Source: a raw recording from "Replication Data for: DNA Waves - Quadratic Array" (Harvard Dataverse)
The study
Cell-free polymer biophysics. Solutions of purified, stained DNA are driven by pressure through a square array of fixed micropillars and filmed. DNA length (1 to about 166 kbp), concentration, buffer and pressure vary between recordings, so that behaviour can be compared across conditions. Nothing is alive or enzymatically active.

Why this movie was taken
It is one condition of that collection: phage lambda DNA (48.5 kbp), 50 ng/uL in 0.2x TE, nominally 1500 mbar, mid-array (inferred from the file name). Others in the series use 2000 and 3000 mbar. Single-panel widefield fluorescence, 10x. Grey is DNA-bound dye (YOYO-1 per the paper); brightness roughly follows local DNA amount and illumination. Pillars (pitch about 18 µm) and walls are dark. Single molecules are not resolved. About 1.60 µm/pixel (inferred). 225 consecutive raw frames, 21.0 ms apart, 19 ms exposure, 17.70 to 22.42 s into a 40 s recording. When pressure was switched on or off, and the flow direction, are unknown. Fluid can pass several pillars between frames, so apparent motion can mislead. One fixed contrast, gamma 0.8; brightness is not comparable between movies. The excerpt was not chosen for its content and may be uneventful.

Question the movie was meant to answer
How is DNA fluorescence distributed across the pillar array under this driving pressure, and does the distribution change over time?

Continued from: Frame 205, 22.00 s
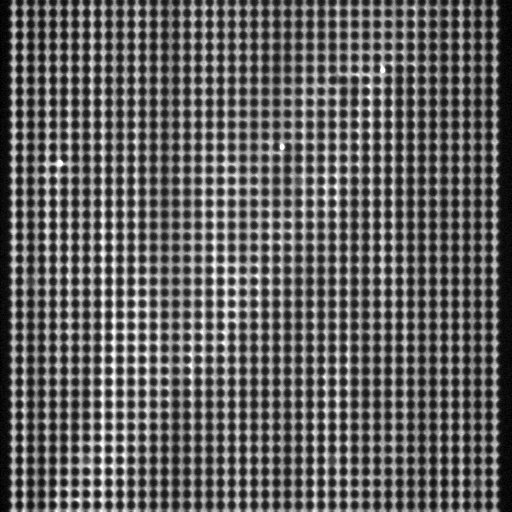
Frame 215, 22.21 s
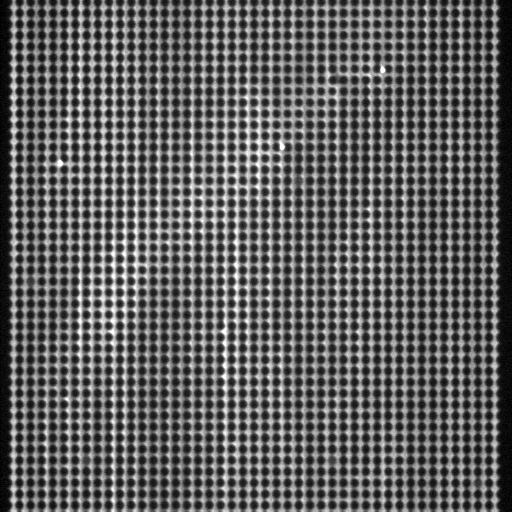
The solution keeps its oblique pathway linked for much of this interval while advancing it. By about 22.10 s DNA fills stepped cross-gaps from the near-wall segment through mid-array to the dark site. The near-wall staircase moves along the columns at roughly 1.2 mm/s and the mid-array part at about 1.1 mm/s. Column groups carrying DNA nearly in step probably preserve this part of the band.

The leading part past the midline moves more slowly, at about 0.9 mm/s. DNA fills stepped cross-gaps just upstream of the dark site from about 22.06 to 22.15 s, then disperses there by 22.21 s. With the trailing end moving faster, the diagonal flattens to nearly one post per column, as in earlier waves. Brief holding or deflection by the blocked gap may add to this, but uneven column speeds alone could suffice. At the mid-array spot, DNA-rich cross-gaps now lie on the near-wall side, as the passing edge would produce without any rerouting.

A DNA-poor region follows the near-wall part, and long mid-array lanes trail from the entry end, with no dense near-wall successor yet.

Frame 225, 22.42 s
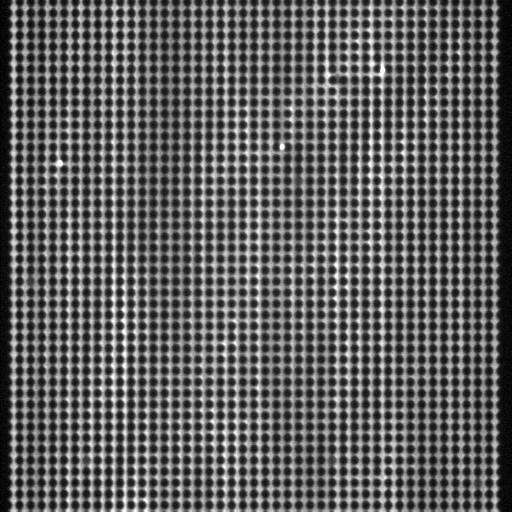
The solution pulls its oblique pathway apart. The near-wall staircase advances at roughly 1.2 mm/s and by 22.42 s has lost its bright cross-gaps, while mid-array DNA thins from about 22.27 s. A broad DNA-poor strip opens between them, probably as flow gathers DNA into neighbouring columns, although arrival of leaner solution could look similar. Both parts fade in the regions where earlier waves faded, so position along the array seems to matter as much as timing.

Replacement parts already follow. A mid-array patch with lit cross-gaps appears by 22.36 s, then loosens into broken steps, as long DNA-rich lanes extend from the entry end near the wall.

DNA also thins around the dark site by about 22.29 s, then outlines it in a bright hook at 22.36 to 22.38 s. The cross-row to the lodged object weakens and recovers over the same period without disappearing, now meeting long lanes past the midline. Obstacles thus shape local routes, but passing waves govern how much DNA fills them.

Across this excerpt, DNA stays unevenly spread, with oblique enrichment forming and dissolving irregularly. Elastic instability remains plausible, but stress was not measured.

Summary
Pressure drives a crowded solution of flexible lambda DNA through fixed posts. Flow probably stretches the coils between posts, and their recoil stores elastic stress that can feed back on flow, though neither was measured. From 17.70 to 22.42 s, DNA lies in lanes along the pillar columns and in oblique, stepped waves. Within waves near the wall, gaps between successive posts brighten by roughly a third and lanes by about an eighth. In similar square arrays these gaps hold vortices that accumulate and shed DNA (PMC10893274). Waves move along the columns at about 1.0 to 1.4 mm/s, usually a little faster near the wall, so several flatten from about 1.35 to one post per column. Near-wall DNA arrives most strongly at about 17.97, 18.63, 19.22, 19.41, 19.74, 19.91, 20.21, 20.65, 21.26, 21.60 (weak) and 21.94 s. Each near-wall segment fades about 0.5 mm into the field. DNA skirts a fixed blocked gap throughout. A compact object lodged at 21.20 s, and a DNA-filled cross-row, earlier only brief, joined it to that gap from about 21.30 s.

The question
DNA fluorescence is uneven: lanes and travelling oblique waves, separated by DNA-poor strips, overlie a continuous background. The pattern changes over tenths of a second, with waves 0.2 to 0.7 s apart, and shows no trend towards uniformity. The region toward the opposite wall stays more even. In excerpts of the series at 2000 and 3000 mbar, the waves tilt the same way but move faster (about 1.8 and 3.1 mm/s, against 1.2 here), arrive on average about 0.3 s apart instead of 0.5 s, and show stronger relative contrast. Pressure therefore appears to set pace and strength more than shape, from one excerpt each. Switching times are unknown and brightness is not calibrated to concentration. Elastic instability, flow direction and fluid speed remain inferred.

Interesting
1. The waves tilt the same way here and at both higher pressures, although circular posts can produce both mirror-image tilts with equal probability (PMC10603618). An inlet bias, slight misalignment, defects or self-reinforcing flow could select it. The tilt is clear; its cause is not. Reversing the flow, rotating the array and using clean replicate devices would test this.

2. Waves seem to break apart, but mostly they fade in similar places: near-wall parts about 0.5 mm into the field, mid-array parts farther on. Post gaps probably fill and then empty there; sideways transfer is only moderately likely. Sparse differently labelled DNA and tracer beads, filmed faster, would separate DNA transport from fluid motion; polarised imaging could report stretching.

3. Obstacles leave persistent local routes, most clearly the cross-row after 21.30 s. The lodged object probably deflects flow sideways, yet waves preceded it and reached past both obstacles, so it is not needed to start them. I am fairly confident about the local effect. Adding a blocked gap by design, in DNA and in a Newtonian fluid of matched viscosity, would test whether elasticity extends it.

